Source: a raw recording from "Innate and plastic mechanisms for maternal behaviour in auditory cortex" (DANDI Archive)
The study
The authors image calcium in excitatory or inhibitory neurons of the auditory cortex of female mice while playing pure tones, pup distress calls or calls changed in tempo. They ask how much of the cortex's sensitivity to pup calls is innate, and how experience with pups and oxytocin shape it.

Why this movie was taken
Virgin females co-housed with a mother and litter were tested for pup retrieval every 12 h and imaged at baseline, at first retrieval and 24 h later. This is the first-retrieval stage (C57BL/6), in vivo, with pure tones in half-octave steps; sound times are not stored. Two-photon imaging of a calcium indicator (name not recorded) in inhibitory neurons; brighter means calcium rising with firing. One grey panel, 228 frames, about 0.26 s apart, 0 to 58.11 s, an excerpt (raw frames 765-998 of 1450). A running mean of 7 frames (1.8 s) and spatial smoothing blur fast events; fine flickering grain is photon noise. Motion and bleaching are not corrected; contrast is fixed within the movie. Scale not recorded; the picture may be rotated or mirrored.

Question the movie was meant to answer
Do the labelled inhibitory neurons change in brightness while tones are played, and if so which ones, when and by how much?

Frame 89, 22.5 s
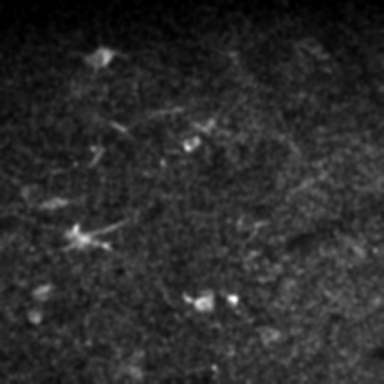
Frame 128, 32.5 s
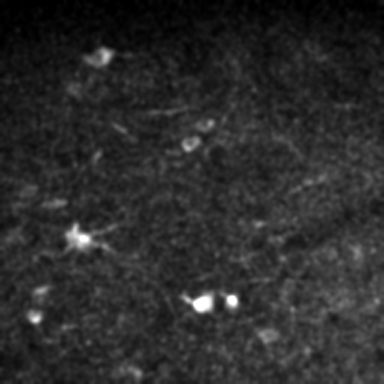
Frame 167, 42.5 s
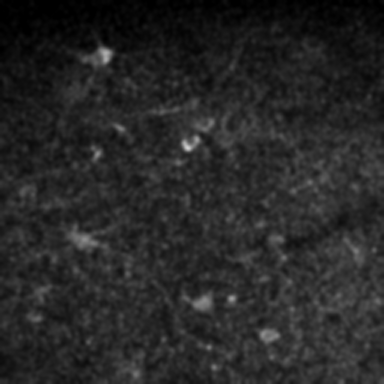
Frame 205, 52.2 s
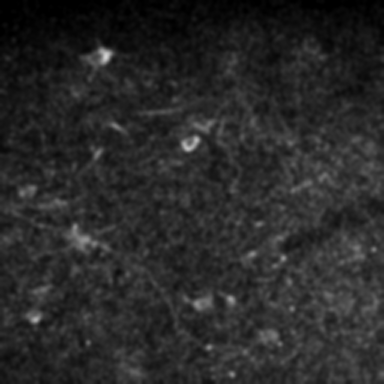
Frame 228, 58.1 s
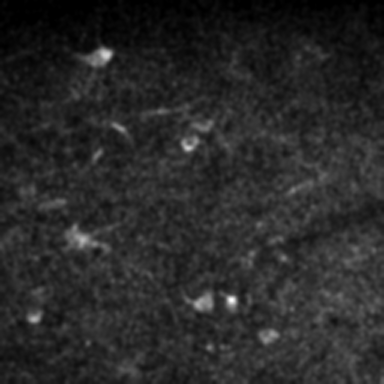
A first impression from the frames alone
A separate set of structures lights up about halfway between the regular neuropil rises. Neuropil rises begin near 28.7, 34, 44 and 54.3 s. A different pattern is visible about 2 to 3 s later, at 31.5, 36.4, 46.3 and 56.3 s. The views at 31.5 and 36.4 s nearly match: the same spot by the vessel, a thin oblique streak, a short bar below it, the side process of the very bright soma, and a forked thick-process cell. At 46.3 and 56.3 s only part of the set returns, mainly the neighbour, and at 56.3 s also the thick-process cell and the side-edge soma. The spot is also bright at 6.4 and 26.4 s, but at 24.8, 44.8 and 54.8 s it brightens with the neuropil as well. The notes treat these late peaks one by one. Their joint recurrence suggests a second phase of each cycle, perhaps an offset or rebound response, late recurrent inhibition, or a repeated small movement after the tone. The late phase is inference; the recurrence is seen.

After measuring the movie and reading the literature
Inhibitory cells brighten after some neuropil rises
In the second half of one recording a few inhibitory nerve cells brightened about two seconds after four of five regular brightenings of the surrounding tissue, but once the picking of cells and of half is allowed for this is no more than chance would give, and five other movies do not show it.

The test that matters most went against the claim. When shifted data may also choose their best seven of 16 structures and best half, the late phase is not unusual (p=0.193; with 20 blindly chosen patches p=0.741). The decisive tests, folding the full recording and aligning to tone times and movement, cannot be run.

What is seen is this. The neuropil pulses every 5.13 s, 20 raw frames, with one cycle missing near 39.7 s; this is probably the tone cycle, but no sound times are stored. In the second half, the thick-process cell, the very bright soma, its neighbour and the side-edge soma peak near 32, 37, 47 and 57 s in changing combinations. At four of the last five neuropil events at least 4 of 7 measured structures were brighter 2.3 s after the step, against one of the first three events. The neighbour steps up 2.3, 1.8 and 1.5 s after three of the neuropil steps.

Much speaks against a fixed second phase. The 49.7 s event has 2 of 7 structures; the neighbour peaks at 39.4 s with no neuropil event; around 24 s cells rise with the neuropil. The uncorrected p values (0.009 for the last five events, 0.018 for all eight) were computed on cells and a half chosen because the effect was seen, and they weaken to 0.105 and 0.355 without neuropil subtraction. The vessel-side spot belongs with the neuropil at 0.3-0.8 s lag. The 31.5 and 36.4 s views are alike only slightly outside the large somata (r=0.14), the later two hardly at all.

Processing could contribute. The 1.8 s running mean stretches brief events, subtraction can create an apparent lag (23% of random patches have best lag 1.4-2.7 s), the bright soma is clipped at its peaks, and 58 s is a short excerpt. None of this makes the neighbour's raw jump near 56 s. Sideways motion after 25.6 s is small, at most 0.67 px; a slight axial shift is not excluded, since the ring soma changes slightly.

I therefore favour slow shared activity: these cells follow one another (up to 0.79) more than the neuropil, and in the late half their preferred interval is 6-7 s, not 5 s. Cause is untested.

Five of five other movies show no such set, though the blind test misses it here too. The source paper could not be opened. The nearest opened work, PMC8057817, reports OFF responses within 300 ms of sound end; nothing beyond it is established here.

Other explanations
1. Delayed second phase of each trial (late recruitment by certain tones, or a sound-triggered arousal or twitch signal), about 15%. For: 4 of the last 5 events; tuning could explain skipped events. Against: 1 of the first 3, p=0.193 after selection, 0 of 5 movies, no stimulus log.
2. Offset or rebound response in the strict sense, about 3%. For: known in auditory cortex (PMC8057817, PMC9525174). Against: the published analysis window ends 300 ms after the sound; a lag of 1.5-2.3 s would need a tone of a second or more, and tone length here is unknown.
3. Small repeated movement, about 8%. For: clear motion at 9-20 s (median shift 0.90 px, max 1.35), and a thin streak and bar appear with the spot at 31.5 s. Against: after 25.6 s shifts are small (median 0.22, 95th percentile 0.51, max 0.67 px), and the top soma keeps its shape across phases (r 0.970-0.974, versus 0.93-0.95 against 13.5 s). The ring soma differs slightly between late and neuropil frames (0.900, versus 0.921 within neuropil and 0.941 within late), which may be added neuropil or a small axial shift; no z-stack can decide.
4. Neuropil subtraction and temporal averaging as the main cause, about 9%. For: the lag loses significance without subtraction; 23% of random ROIs have best lag 1.4-2.7 s and 7% also reach r>=0.55; the ring soma gains a 1.8 s lag only with full subtraction. Against: no random ROI of 150 reached 0.66, and the raw neighbour rises 539, 800, 1303 from 53 to 57 s.

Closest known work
Nearest opened: PMC8057817 (passages). Two-photon imaging in awake mouse auditory cortex; OFF responses analysed from 50 ms before to 300 ms after sound end. Same: activity after the onset response. Different: known sounds of 1-2 s, not inhibitory-only, much shorter delay. Left as new here: nothing established; only a possible 2 s delay in a few inhibitory cells.
PMC9525174 (opened, passages): offset responses in parvalbumin and somatostatin interneurons by electrode; same cell class, known stimulus, spikes.
PMC13326863 (opened, passages): tones trigger whisking at 67-100 ms and spontaneous whisking modulates some auditory cortical cells; offers an arousal or movement route, no late inhibitory set in the passages read.
PMC6751373, PMC8058405, PMC4460767, PMC9683790 (not opened; search openings only): movement and VIP-cell activity in auditory cortex; related in kind only.

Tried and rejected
Folding at 5.12 s: late half peaks at about 0.65 of the cycle, whole clip nearly flat (-0.21 to 0.16). Inverting the running mean for single-frame jumps: marks neuropil pulses as brief, no sign at the late frames. Frame similarity against lag: no bump at 5.1 or 10.2 s. Principal components: the first, 50% of variance, is the neuropil pulse; the third carries the late cells, at about 24, 31, 37 and 57 s. Planted 1 SD pulse at 2.3 s added to the group: p=0.009, so a strong effect on all eight events would be found by the uncorrected test. Clipping: few pixels overall (0.02%), but 0.53, 0.26 and 0.02 of the bright soma at 32, 37.1 and 47.9 s, so its peak heights are underestimated. The 'bar' ROI was too dim to use.
Not possible here: folding all 1450 unaveraged frames, aligning to tone times, comparing with body movement or silent trials, axial-motion correction.

